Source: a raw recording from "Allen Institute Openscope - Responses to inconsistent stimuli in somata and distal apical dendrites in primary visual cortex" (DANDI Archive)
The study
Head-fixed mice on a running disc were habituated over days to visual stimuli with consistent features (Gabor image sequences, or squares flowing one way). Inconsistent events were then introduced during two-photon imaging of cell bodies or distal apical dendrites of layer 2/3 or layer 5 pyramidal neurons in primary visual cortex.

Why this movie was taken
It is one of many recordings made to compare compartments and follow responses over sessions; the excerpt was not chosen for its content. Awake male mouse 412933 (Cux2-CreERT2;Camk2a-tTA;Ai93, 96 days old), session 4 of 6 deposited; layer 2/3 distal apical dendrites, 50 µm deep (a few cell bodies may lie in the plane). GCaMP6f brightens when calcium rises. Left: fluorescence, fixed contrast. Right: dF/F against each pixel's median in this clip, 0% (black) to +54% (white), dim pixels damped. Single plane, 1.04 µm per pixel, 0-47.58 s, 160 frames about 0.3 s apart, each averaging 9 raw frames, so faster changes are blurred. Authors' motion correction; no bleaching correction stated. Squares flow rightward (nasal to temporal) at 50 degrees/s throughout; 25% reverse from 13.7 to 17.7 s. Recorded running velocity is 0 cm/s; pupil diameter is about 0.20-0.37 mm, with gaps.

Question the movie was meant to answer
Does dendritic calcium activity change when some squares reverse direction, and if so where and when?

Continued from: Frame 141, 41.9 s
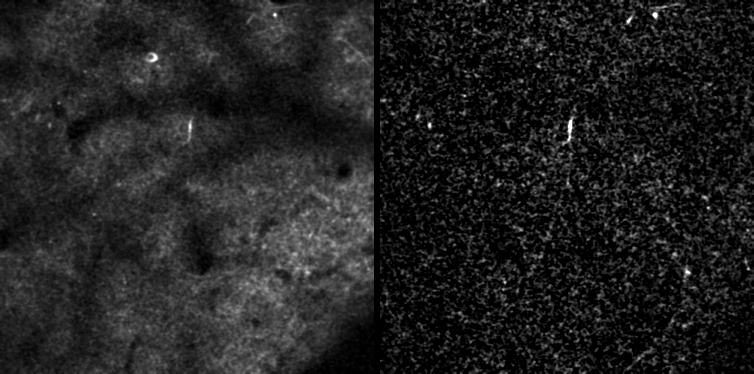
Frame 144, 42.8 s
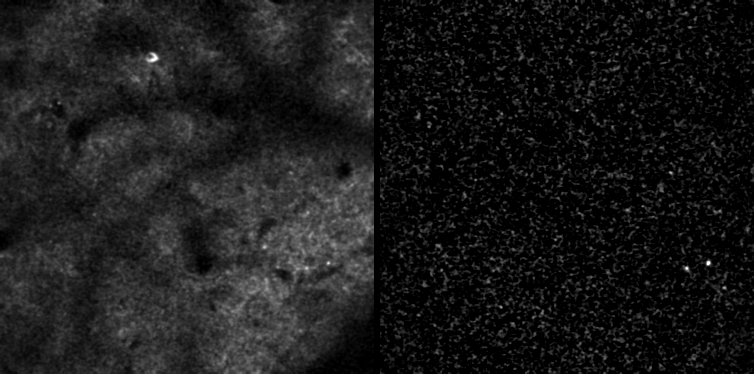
The neuron behind the short upright branch carries its calcium signal through a much longer stretch of tuft, then clears it in steps, all under consistent flow. At 42.2 s the short segment is still strong, and fine side processes plus a thin, interrupted continuation, only a faint trace at 41.9 s, join it, spanning nearly 200 µm. The same continuation lit at 29.6 s, so this is probably one dendrite in a back-propagating or dendritic spike, and the "short branch" of 41.9 s is just its best-focused or thickest part. The edge group that usually accompanies it is active too, perhaps as part of the same tuft.

By 42.5 s the thin continuation is lost while the short segment and the edge spot persist. Thin dendrites may clear calcium faster, or the stout part may have had more entry. By 42.8 s both are dark and the mesh is dimmer with its texture unchanged, as expected if activity rather than focus has fallen.

Two spots about 23 µm apart in the dense mesh are now active. One is near a site lit at 41.9 s, so it may have fired again.

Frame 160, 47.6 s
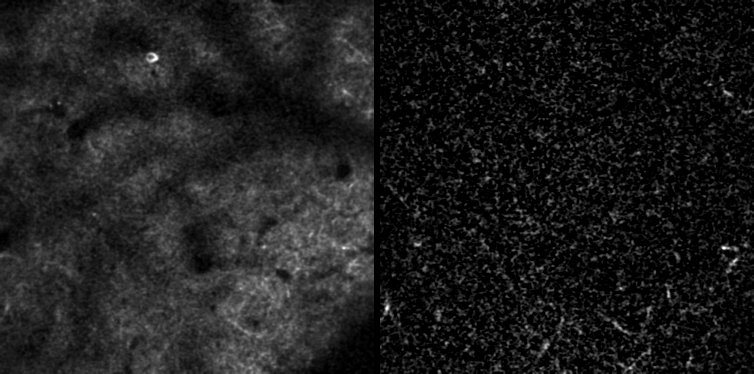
The tufts end the clip as they began, swinging from near silence to activity at many sites without any reversal. At 43.4 s a group of short processes and spots in the dense mesh lights with others near the edge, and by 43.7 s the layer is dark. At 44.3 s the two short processes of 18.6 s relight far from the dense mesh, with a compact spot at the field's edge. That spot stays on at 44.6 s, is dark to 45.5 s, strong at 45.8 s, faint at 46.1 s and strong again at 46.7 s, suggesting repeated calcium entry at one spine or steep dendrite. The short upright branch and its edge group return weakly at 45.8 s.

At 46.1 s the rounded profile beside a vessel-like gap lights and has largely cleared by 46.4 s, suiting brief firing in a small soma or thick trunk. At 47.3 s the stout segment and its trail fire again, this time without the interrupted upright branch, so the set can be recruited in part, or two cells share it.

By 47.6 s these are dark, and thin curved branches and a forked process are active along several edges of the field, probably in several neurons. Against such variable ongoing activity, this single trial shows no clear reversal response, but cannot exclude a weak one.

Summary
Layer 2/3 tufts receive feedback and local input near the cortical surface. GCaMP6f reports calcium from synaptic input, dendritic spikes or back-propagating action potentials, which one plane at 0.3 s per frame cannot separate. In this still mouse, the tufts alternated between near silence, sparse sites and wider bouts. Bursts came at 0.9, 2.1, 7.2, 12.0, 19.7, 23.0-24.2, 27.2, 29.6 and 40.7-42.2 s, with smaller bouts at 35.3, 36.2 and 47.3-47.6 s, all during consistent flow. Most branches cleared within about half a second, suiting brief spikes and fast calcium removal, while some compact spots, perhaps spines or steeply running dendrites, lasted about a second or more. Two branch sets recurred separately, probably as the tufts of different neurons, and activity often passed between distant branches. During the reversal (13.7-17.7 s), only scattered sites were active. The mesh brightened in many bursts without a measurable change in its fine structure, vessel-like gaps or the bright ring, so refocusing is not a likely cause of the main signals, though a small shift cannot be excluded.

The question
The movie answers this only partly, and weakly. No field-wide dendritic response was visible when the squares reversed. One spot was active at 13.8 s, about five sites including a curved branch at 14.1 s, one strong spot at 14.7 s, a few sites at 15.6-16.8 s, and almost none from 17.1 s. The reversal averaged about 1.3 active sites per frame against 3.5 in the rest of the clip, and only about 5% of equally long windows were as quiet. One trial cannot show suppression, since another lull (38.3-40.4 s) came without reversal. The 14.1 s activity could be a weak response or chance. The burst at 19.7 s, two seconds after normal flow returned, involved a set that also fired before any reversal. Many trials, tracked branches and depth controls are needed.

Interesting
1. A stout segment, its trail of pieces and, except at 47.3 s, an interrupted upright branch fire together at 0.9, 7.2, 19.7, 23.0, 36.2, 40.7 and 47.3 s, and never during the reversal. In the first six, 8-11 of 13 pieces relight. One neuron's tuft is the simplest reading; a recurring ensemble is possible. I am confident of the recurrence, less of identity. Sparse labelling, tracing and simultaneous soma-tuft imaging would test this.

2. A short upright branch fires repeatedly from 26.3 s on, usually with the same group at the field's edge (27.2, 29.6, 34.7, 41.9-42.5, 45.8 s), and with an aligned continuation at 29.6 and 42.2 s. Weak events may stay near the thick part or fall below detection beyond it. Confidence is moderate; faster imaging of a traced dendrite could show whether spread varies between spikes.

3. A rounded profile lights one frame before four of the seven stout-segment bursts (0.6, 6.9, 19.4, 22.7 s), yet also fires alone and is silent at 36.2 and 40.7 s. It may be a small soma or trunk of a cell sharing input with that set, or the timing may be chance. Confidence is low to moderate; a z-stack, longer recording and targeted electrophysiology would help.

4. The pupil was widest at 24-28 s and 40-42 s, in two of the busiest stretches, so arousal may favour bursts, but across the clip the relation was weak. Longer recordings with face video and complete pupil tracking could test it.

